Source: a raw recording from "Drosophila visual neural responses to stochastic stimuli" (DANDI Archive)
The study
The authors altered ion channel expression in single cell types of the living fly's motion-detection circuit, to ask how input timing relates to the speed tuning of direction-selective T4 (light edges) and T5 (dark edges) cells. T4 receives excitation from Mi1 and Tm3, and inhibition from Mi4 and CT1.

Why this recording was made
It is one of many, across manipulated flies and genetic controls, and was not chosen for what it shows. This female overexpresses the potassium channel slowpoke in Mi1; the imaged T4 and T5 cells carry GCaMP6f (brighter as calcium rises). Left: fluorescence, fixed contrast. Right: dF/F against each pixel's 25th percentile in this clip, -30.1% (black) to +477.6% (white), dim pixels damped. The session included isolated bars; the stimulus during this clip and its times are not stored. The clip covers 0 to 59.69 s (raw frames 1-780 of 12762, 4 averaged per frame, 195 frames), assuming 13 Hz; the series header says 3 Hz, taken as an error. No scale. Smoothed by 1 px, enlarged 2x, possibly rotated or mirrored. Frames appear already motion-corrected; 38 raw frames were moved back, so black margins and jumps can occur. Stripes or uniform flicker are probably stray stimulus light.

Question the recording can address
Where and when does calcium-dependent fluorescence change in T4 and T5 cells of this fly during the session's first minute?

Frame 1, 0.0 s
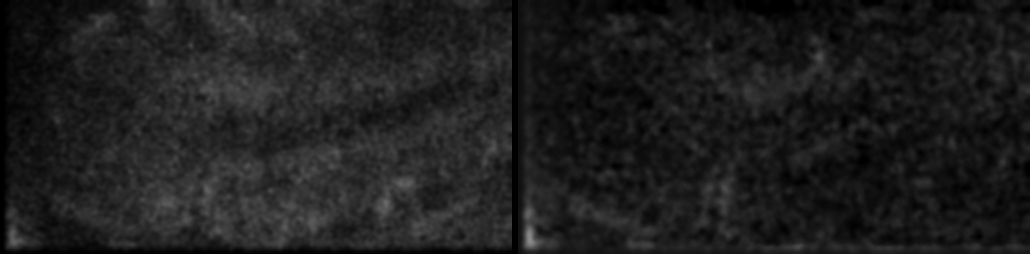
T4 and T5 cells are the first strongly direction-selective neurons in the fly's motion pathway. T4 dendrites in the medulla compare neighbouring points of the image, combining excitation from Mi1 and Tm3 with inhibition from Mi4 and CT1 that is offset in space and time. T5 does the equivalent for dark edges in the lobula. From other work, each has four subtypes whose axons end in four lobula plate layers, one per motion direction [PMC5582866].

In this fly, Mi1 carries extra slowpoke, a calcium-activated potassium channel that could speed Mi1's repolarisation and so shift the timing of one T4 input. T5 is fed by Tm cells and CT1 rather than Mi1 [PMC6338461] and offers an internal comparison. GCaMP6f reports the resulting calcium, lagging the voltage.

At the start the population is quiet. The reporter gives dim, grainy neuropil fluorescence, in broad bands separated by an oblique dark, poorly labelled gap; these are probably axon terminal layers, though the frame alone cannot identify them. The dF/F map sits near baseline almost everywhere, including the close-up, with only a faint arc and a faint oblique strip near one neuropil edge slightly raised, too weak to call a response. The bright corner lies on the image border and is probably not neural.

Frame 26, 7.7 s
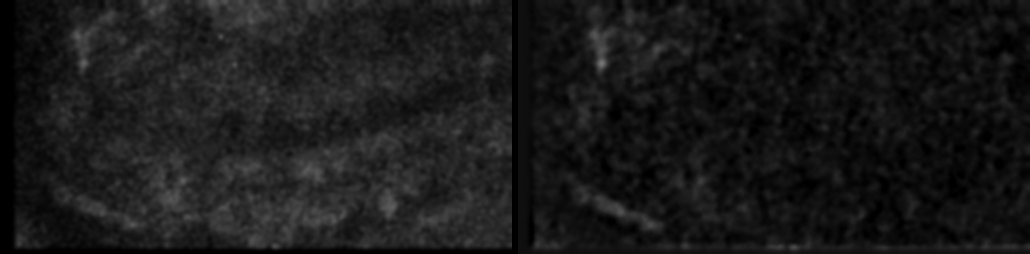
Two small groups of T4/T5 processes now show raised calcium-dependent fluorescence, while most of the population stays near baseline. After brief, weak patches in the band on one side of the dark gap around 0.6 to 2.8 s, the neuropil was quiet until at least 6.8 s. A thin oblique strip was rising by 7.1 s, and by 7.7 s a short, narrow spot near the same end of the neuropil had joined it, in both raw fluorescence and dF/F, so each rise took about a second or less.

Such restricted activity suits retinotopic cells: an isolated bar would excite only columns viewing it, and the strip could be terminals sharing a layer and preferred direction. Spontaneous activity is also possible, and without stimulus times I cannot separate T4 from T5 or judge Mi1's altered timing. The gap's outline has changed too, so a focus shift may contribute.

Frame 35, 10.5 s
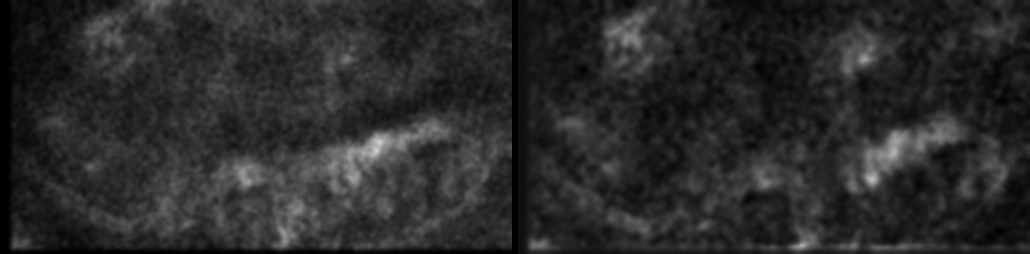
T4/T5 activity now spreads from a few processes to several separate groups. The short spot was gone by 8.3 s, while the oblique strip only dimmed at 8.6 s and had strengthened again by 9.2 s, so its signal was largely sustained rather than two clear responses. A branched process at the neuropil edge followed by 9.5 to 9.8 s. The band bordering the dark gap was faint at 9.5 s, patchy at 9.8 s and bright along much of its length by 10.2 to 10.5 s, with further patches across the gap, while the strip dimmed.

This staggered recruitment would suit a stimulus crossing successive retinotopic columns, or a change in motion direction engaging another layer's subtype; both are guesses. The band's patchiness probably reflects clusters of terminals or dendrites. Tissue movement may contribute, since outlines shifted and a small area fell below its surroundings in dF/F, but the band's stepwise rise over about a second suggests real calcium entry. Mi1's effect remains unresolvable.

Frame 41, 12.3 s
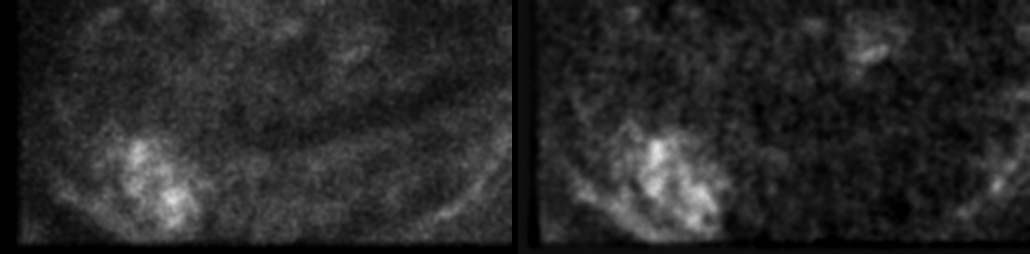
T4/T5 activity passes from one group to the next along the neuropil. As the band bordering the dark gap faded, a compact neighbouring group that was faint at 10.5 s brightened by 10.8 s, peaked near 11.1 s and was almost gone by 12.0 s. A third, larger cluster near the far end then appeared by 12.0 s and by 12.3 s had enlarged into several bright clumps. A patch across the gap brightened until about 11.1 s and weakened but persisted.

This handover strengthens the idea of a stimulus reaching successive retinotopic columns, though tissue between the second and third groups stayed quiet, so separate bars or spontaneous bursts remain possible. The fading is compatible with calcium clearance plus GCaMP6f's decay once drive ends. The cluster's brightness in raw fluorescence favours real calcium entry, whereas the thin arcs at the neuropil edges could partly reflect tissue shift, since the field moved near 12 s. T4 and T5 cannot be separated here, so Mi1's effect stays open.

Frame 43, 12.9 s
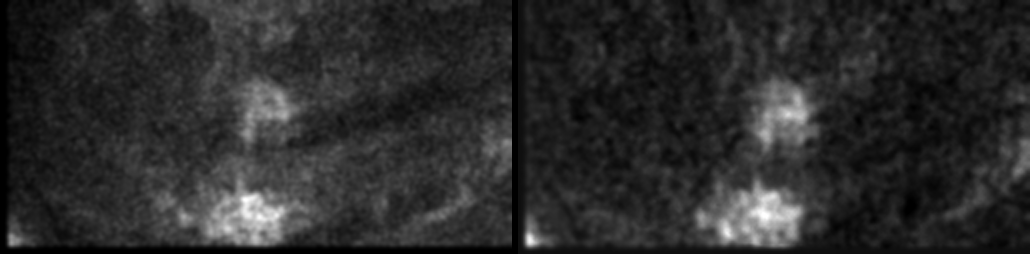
T4/T5 activity now moves through the neuropil as a travelling patch, back from the far end toward its middle. The clumps bright at 12.3 s were largely dim by 12.6 s, while processes beside them brightened. By 12.9 s the strongest calcium signal lay further along still, in tissue that was near baseline 0.6 s earlier. The frame itself shifted only slightly, and the opposite way, so sideways tissue motion cannot explain this, though a focus change could reshape the clumps.

A second group lit up across the dark gap at 12.6 s and broadened by 12.9 s, roughly opposite the first. These may be processes at matching retinotopic positions in different layers or neuropils, responding to the same part of the image; that is a guess. The older patch across the gap faded.

Ordered, adjacent recruitment favours a moving edge or bar over independent spontaneous bursts, but which cells are T4, and thus receive Mi1 input, remains unknown.

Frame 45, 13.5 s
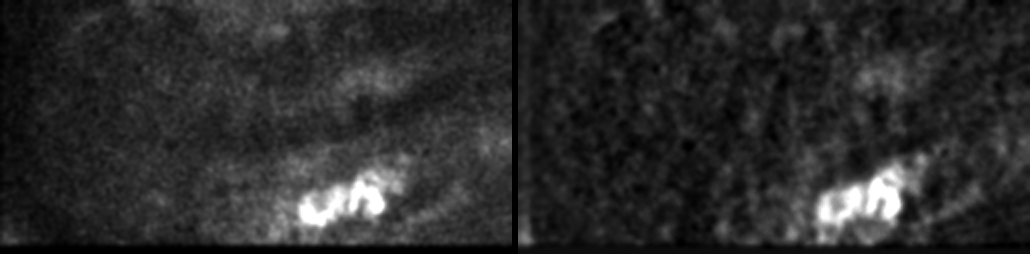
The travelling T4/T5 calcium response continues the same way and becomes much stronger. The patch bright at 12.9 s dimmed as its neighbours rose by 13.2 s. By 13.5 s the signal had passed to processes that were near baseline 0.6 s earlier, and these now saturate the dF/F display (at least +478%). Their looped, lobed shapes with dimmer centres probably reflect clustered axon terminals or dendritic branches.

The response runs about twice as far from the dark gap as the band that was bright at 10.5 s, so another layer, perhaps with another preferred direction, is probably active. The group across the gap jumped in the same direction by 13.2 s, though it stayed weak. This parallel advance supports the guess that both groups follow one image feature through matching retinotopic maps. The gap stayed roughly in place, so sideways tissue motion cannot explain the advance.

The old group lost a little over half of its signal within 0.3 s and about 80% within 0.6 s. That suits drive ending, since GCaMP6 signals decay at about 1 to 5 per second at 20 °C [PMC5138832]. Focus could still affect the new cluster's brightness. Without stimulus times or T4/T5 identity, the strong response cannot be attributed to Mi1's extra slowpoke.

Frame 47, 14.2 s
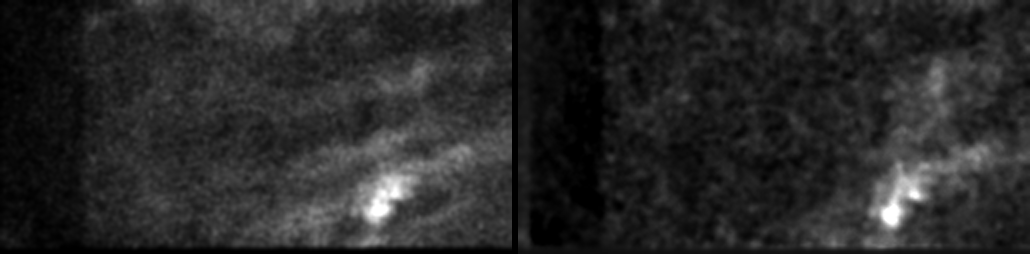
The travelling T4/T5 response advances one more step, then weakens. By 13.8 s the trailing cluster had collapsed to a faint haze while its leading neighbour filled in and saturated the dF/F display. The group across the dark gap shifted the same way and brightened. Because one part fell as the adjoining part rose, with the gap nearly still, this handover probably reflects drive ending in some cells and beginning in the next, as a moving edge or bar would produce.

By 14.2 s the leading cluster has shrunk to two bright spots, and weaker calcium signal extends further along its band. The group across the gap has dimmed, and a faint haze partly bridges the gap. Calcium clearance could explain the dimming, but the tissue moved here: a dark margin marks a large correction and the bands look different. Refocusing or blur may therefore account for much of the dimming, the bridge and the extension, so this step cannot give a decay time or reveal Mi1's effect.

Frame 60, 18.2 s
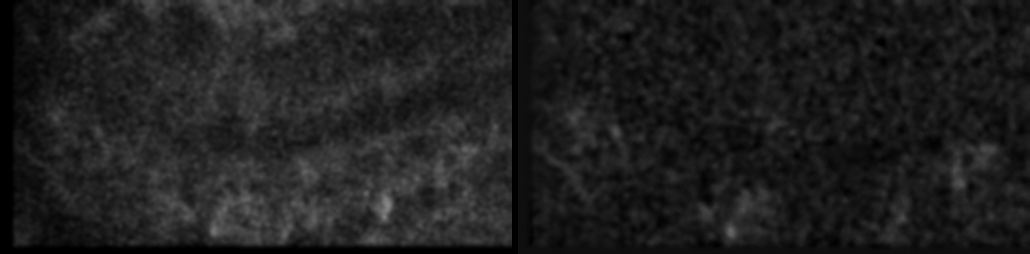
The travelling T4/T5 response runs out toward the field border and the population then stays near rest for the remaining 4 s. At 14.5 s weaker calcium signal lay further along on both sides of the dark gap, so the extension seen at 14.2 s was at least partly a real advance. By 14.8 s the formerly saturated cluster had fallen almost to baseline and did not rebound. Only a faint patch across the gap, at the field border, remained, probably the last of the travelling response leaving view. The haze bridging the gap was also gone once the field had returned to position, so blur may have added to it, and that return prevents reading the 0.6 s fall as a pure calcium or GCaMP6f decay.

Weak, local signals then appear without an orderly sweep: near the old cluster at 16.0 s, further along its band at 16.9 s, and in a separate small group at 17.5 s that becomes more diffuse by 18.2 s. These could be spontaneous activity or weak visual drive. The thin lines at the neuropil edge may reflect tissue shift. One process stays visible in raw fluorescence while its dF/F is mostly low, so it probably has high resting signal. Mi1's effect remains unresolved.

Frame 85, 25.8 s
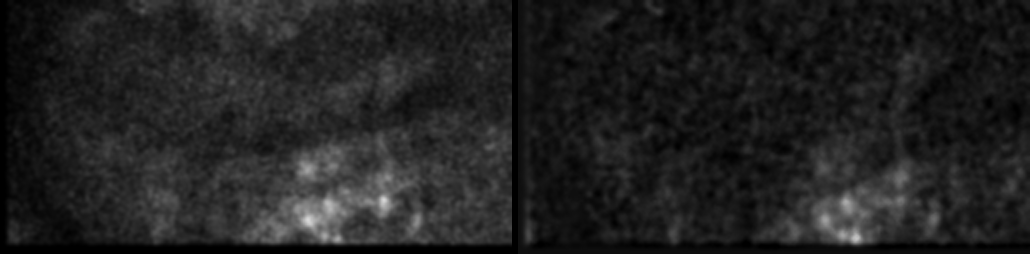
T4/T5 cells return from near-rest to local responses and then to a second travelling sweep, in the same direction as the one at 12.3 to 14.2 s. A weak strip across the dark gap and a small cluster near the neuropil edge were active from 18.5 to 19.4 s, and the population was almost silent by 20.3 s. Two thin, hooked processes were bright by 22.2 s, and branched neighbours joined them by 23.4 s. They stay aligned despite a large motion correction, so sideways movement does not explain them.

By 24.3 s a branched cluster had appeared toward the opposite end, in tissue near baseline at 23.4 s. In each 0.3 s step to 25.5 s the calcium signal then passed to neighbouring processes while those behind dimmed, and by 25.8 s the clumps lie near the hooked processes, with a weak patch across the gap. The patch covers about 0.3 of the field width per second, close to the first sweep, and again runs well away from the gap.

The maps resemble those recorded 12.3 s earlier, in the same order, which favours a repeated moving edge or bar over spontaneous bursts. The hooks, which precede the sweep and stay in place, could have another cause, including a focus change. Neither reveals Mi1's effect.

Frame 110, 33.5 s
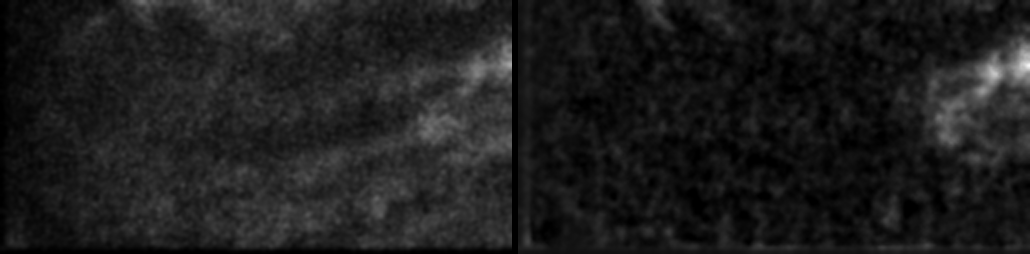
The T4/T5 sweep runs on to the field border, the population falls silent, and a new group then responds strongly at that same end. From 25.8 s the calcium signal passed further along its band at 26.2 and 26.5 s, left only faint traces at the border by 26.8 s and was near baseline by 27.1 s, as expected if the image feature left the columns in view. One small spot stays visible in raw fluorescence with little dF/F, which suggests high resting signal. The population then stays near rest until 33.2 s, apart from a weak patch near the border at 27.7 s and a short, branched group at the opposite end from 31.1 to 31.7 s.

By 33.5 s, processes at the field border have brightened from near baseline within 0.3 s, in raw fluorescence and dF/F. They form an intense oblique strip on one side of the dark gap and a weaker curved group on the other. Both sides responding together supports the earlier guess of matching retinotopic positions in different layers or neuropils, perhaps viewing one bar; a synchronous spontaneous burst remains possible. The gap barely moved, so sideways motion is an unlikely cause, though the thin hook at the opposite edge may reflect tissue shift. Mi1's effect remains unresolved.

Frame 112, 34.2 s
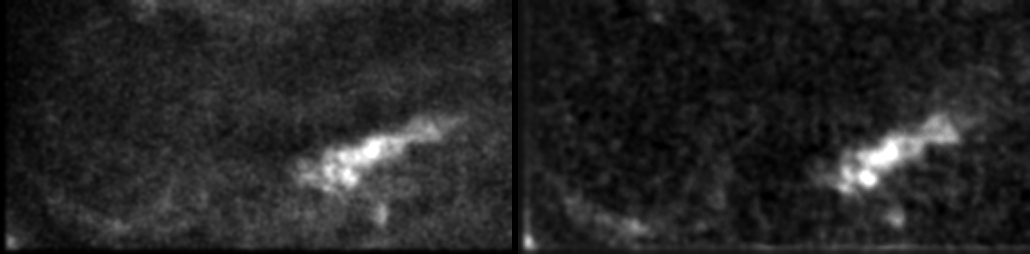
T4/T5 activity shifts inward from the field border, opposite to the sweeps at 12.3 to 14.2 s and 24.3 to 26.5 s, and along a different band, the one bordering the dark gap. By 33.8 s the oblique strip across the gap had faded to a diffuse haze, while the weaker curved group became strong and its inward neighbours began to brighten. By 34.2 s those neighbours hold the strongest calcium signal, clear in raw fluorescence too, while the trailing part has dimmed in place. Such a handover between roughly stationary processes points to drive passing to successive retinotopic positions, as a moving edge or bar would produce, and its beaded form suggests clustered terminals or dendritic branches.

This band lies about half as far from the gap as the earlier sweeps. Separate bands for opposite directions would fit layers with different preferred directions, as in the lobula plate [PMC5582866], though these layers are not identified here. The band across the gap now has no matching strong signal, so the earlier guess of paired positions is weakened.

As the hook at one neuropil edge dims, an arc appears at the opposite edge, so tissue shift or refocusing may affect the strip's rapid fading. T4/T5 identity and Mi1's effect remain unresolved.

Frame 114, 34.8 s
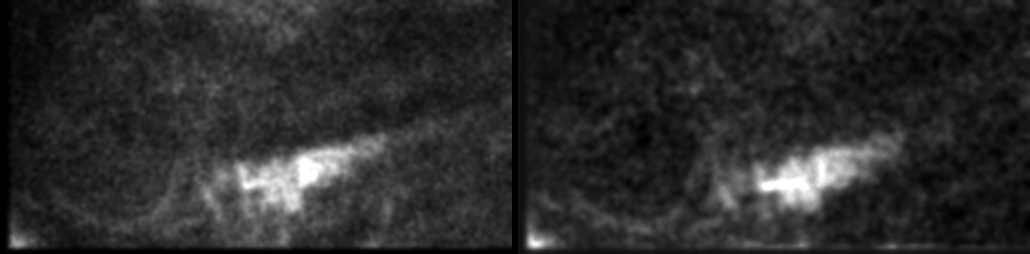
The T4/T5 response keeps travelling inward along the same band, recruiting new processes at its front while those behind lose calcium. By 34.5 s the separate beads had filled into one intense group, and the end nearest the field border had dimmed. By 34.8 s the strongest dF/F lies in processes that were near baseline at 34.2 s, while the earlier peak has fallen to a graded tail rather than to zero. Such a tail would be expected if calcium and GCaMP6f decay outlast the drive as a moving edge or bar reaches the next retinotopic columns.

The active group now includes a thin bright process and short branches crossing the band, probably terminals or dendrites seen from another angle. Some of this change in shape could be refocusing, since the field was shifted slightly and the neuropil-edge arc sharpened. The advance, however, is larger than that shift. No strong partner appears across the gap, so the two bands still respond differently. T4/T5 identity and Mi1's effect remain unresolved.

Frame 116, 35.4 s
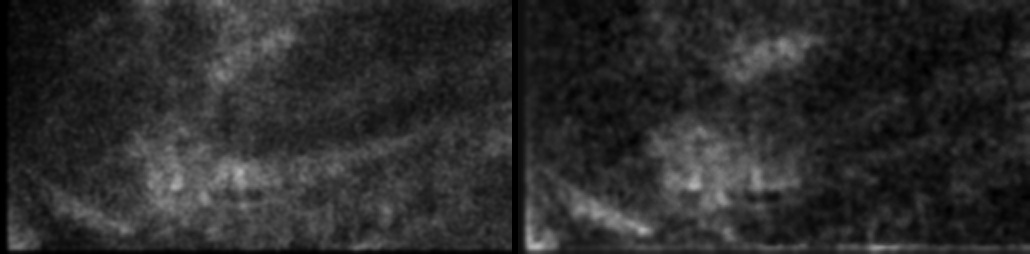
The T4/T5 response keeps moving inward and weakens. At 35.1 s the trailing part of the band had dimmed further, while processes at the front, weak at 34.8 s, saturated the dF/F display. By 35.4 s those processes have lost most of their signal, although an L-shaped remnant stays in place, and a weaker calcium signal has spread further inward, over about as large an area as before. The centre of the response advanced by the same amount as in the previous steps, so the drive had probably moved on rather than stopped, with calcium clearance and GCaMP6f decay behind it. The peak is much lower and the edge arc and non-neural border corner changed too, so refocusing or blur may add to the dimming and diffuse look.

Across the gap, a small spot at 35.1 s has extended inward into a weak strip. This partly revives the guess of paired retinotopic positions, though this group responds later and far more weakly, perhaps because its direction or edge preference differs. Mi1's effect remains unresolved.

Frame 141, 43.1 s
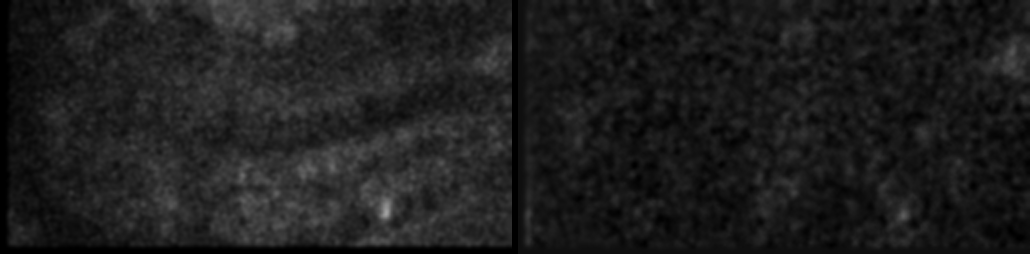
The travelling T4/T5 response continues past the end of the dark gap, and the population then falls back to near rest. At 35.7 s a compact cluster lay further inward, with a stronger peak than the diffuse signal of 35.4 s, and by 36.0 s only a fainter signal remained, further along still. By 36.6 s this group and the weak strip across the gap were at baseline, as expected once drive had left these columns and GCaMP6f had decayed. The neuropil-edge arc vanished too, so some refocusing may have occurred. The spots left at the field border at 36.6 s faded over a few seconds and may be motion-correction edge effects.

Weak calcium signals then appear locally: a spot beside the gap at 39.7 to 40.0 s, a small cluster at 40.9 s, and at 42.2 to 42.5 s a mid-neuropil group spanning both sides of the gap. A patch across the gap, near the border, grew from about 41 s and persists, dimmer, at 43.1 s. A small process is prominent in raw fluorescence but has only modest dF/F, suggesting high resting signal. With no orderly sweep, spontaneous activity or weak visual drive are both possible, and Mi1's effect remains unresolved.

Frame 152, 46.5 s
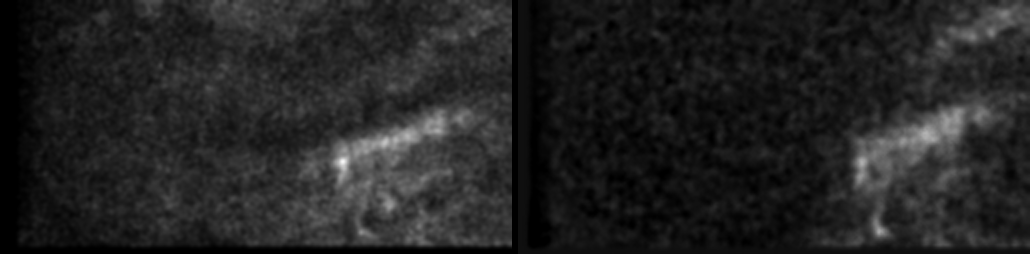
T4/T5 cells go from weak, local activity to a strong calcium response along the band bordering the dark gap, which is already advancing inward, with a second strip across the gap. The border patch seen at 43.1 s was gone by 43.7 s. A separate mid-neuropil patch then rose in place, was clearest at 44.3 to 44.9 s and was fading by 45.2 s, perhaps from weak visual drive or spontaneous activity.

At 45.8 s only diffuse signal appeared toward the field border, on both sides of the gap. By 46.2 s a strip had lit up in the band, and by 46.5 s it reaches further inward and ends in a bright bend, with a thin process leading away, probably neurites or terminals of one layer. The sequence resembles the one from 33.5 to 34.2 s, 12.3 s earlier, which suggests a repeated stimulus rather than a spontaneous burst. A hooked process at the neuropil edge recurs at the site of one bright at 22.2 s. Activation on both sides again suits paired retinotopic positions, weakened at 34.2 s.

The tissue moved greatly, with opposite corrections at 45.8 and 46.5 s, so blur may hide the onset and refocusing may reshape the strip, but the clear rise in raw fluorescence favours calcium entry. Mi1's effect remains unresolved.

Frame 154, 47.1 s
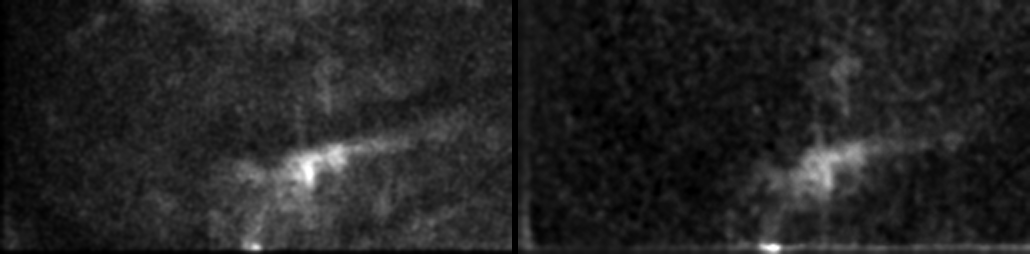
The T4/T5 response travels inward along the band, as it did from 33.5 s, which strengthens the case for a second sweep in that direction. By 46.8 s calcium is concentrated in two intense spots, the leading one beyond the earlier bright bend. They probably mark clustered terminals or dendrites of a few cells. By 47.1 s they have merged into a branched cluster, and weaker signal extends further inward. The band behind keeps a dimming tail, as expected if calcium and GCaMP6f decay outlast drive from a moving edge or bar.

Across the gap, the strip near the border vanished by 46.8 s, then a weak process appeared roughly opposite the active cluster. This modestly supports paired retinotopic positions.

Large opposite corrections weaken the first step, but between 46.8 and 47.1 s the response moves inward by several times the remaining tissue drift. Refocusing may explain the spots' rapid merging, and the bright spot at the field border may be partly an edge effect. Mi1's effect remains unresolved.

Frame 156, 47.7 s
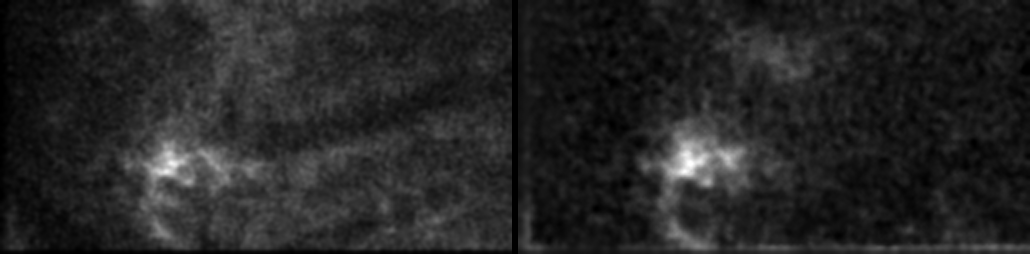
The T4/T5 response keeps travelling along its band in the same direction, which makes the sweep suspected at 47.1 s convincing. By 47.4 s, processes that were near baseline had become two intense spots ahead of the old cluster, which had dimmed to a tail. By 47.7 s the strongest calcium signal had moved on again, into a branched cluster, and the tail was almost gone. The dark gap stayed nearly still, so sideways tissue motion cannot explain steps this large. A moving edge or bar successively driving retinotopic neighbours fits best, with calcium clearance and GCaMP6f decay behind it.

Across the gap, a weaker, diffuse group shifted the same way over both steps, which strengthens the guess of matching retinotopic maps following one feature.

A curved process now runs from the cluster toward the field border, perhaps neurites or terminals joining another layer, though refocusing could have revealed it. The bright border spot faded, compatible with an edge effect. T4/T5 identity, and so Mi1's effect, remain unresolved.

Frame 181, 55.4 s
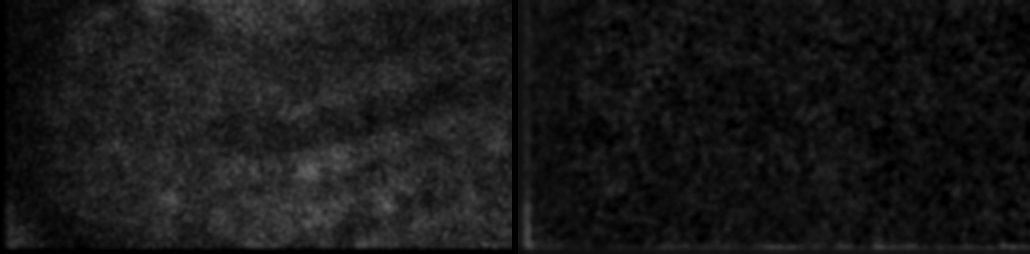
The T4/T5 sweep passes beyond the end of the dark gap, fades, and leaves the population near rest, as the earlier sweeps did. By 48.0 s the active group had broadened into a curved front that joined the two sides around the gap's end, and by 48.3 s its strongest, now weaker, signal lay further along in the direction of travel, near the neuropil edge. By 48.6 s most of it had gone. With the gap nearly still, this suggests drive moving on and then leaving these columns, followed by calcium clearance and GCaMP6f decay. A faint remnant stays at the earlier cluster's place until about 49.5 s and is near baseline by 50.2 s; cells there may keep calcium longer or receive later drive.

At the opposite end of the bands a small clump then shows a calcium signal. It is clearest at 50.5 to 51.1 s, fading by 51.7 s and close to baseline by 52.3 s. Without an orderly advance, weak visual drive and spontaneous activity both fit. The thin arc at the neuropil edge at 52.9 s is probably tissue shift. At 55.4 s a few spots stay visible in raw fluorescence without dF/F, indicating high resting signal rather than activity. Mi1's effect remains unresolved.

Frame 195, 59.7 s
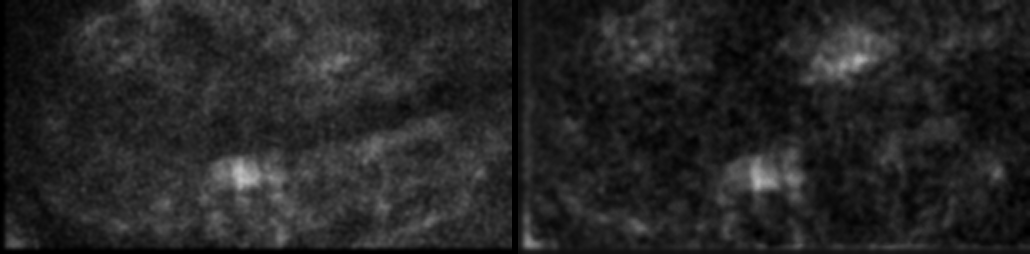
T4/T5 cells go through one brief local response, fall silent, then repeat an earlier pattern as the clip ends. From 56.0 to 56.6 s, branched processes at one end of the bands carry a calcium signal, where a similar group was active at 31.4 s. It fades in place by 56.9 s and is gone by 57.5 s without recruiting neighbours, so a local bar or spontaneous burst fits better than a sweep.

After near silence at 58.2 s, the oblique strip at the neuropil edge, the branched edge process and the band beside the dark gap brighten again by 58.8 to 59.1 s. By 59.7 s the band dims as a compact, bright cluster beside the gap and a broad patch across it lead. This is the order seen from 9.2 to 11.1 s, in the same places, so a repeated stimulus is likelier than a chance burst. Tissue outlines and the edge arc changed too, so refocusing may contribute, but raw fluorescence also rose, favouring calcium entry.

Over the minute, sparse activity alternated with near rest. Two sweeps ran toward the field border in a band away from the gap and two ran inward along the band beside it, each repeated after 12.3 s. Without stimulus identity, T4/T5 identity or a measured comparison with controls, Mi1's effect cannot be judged.

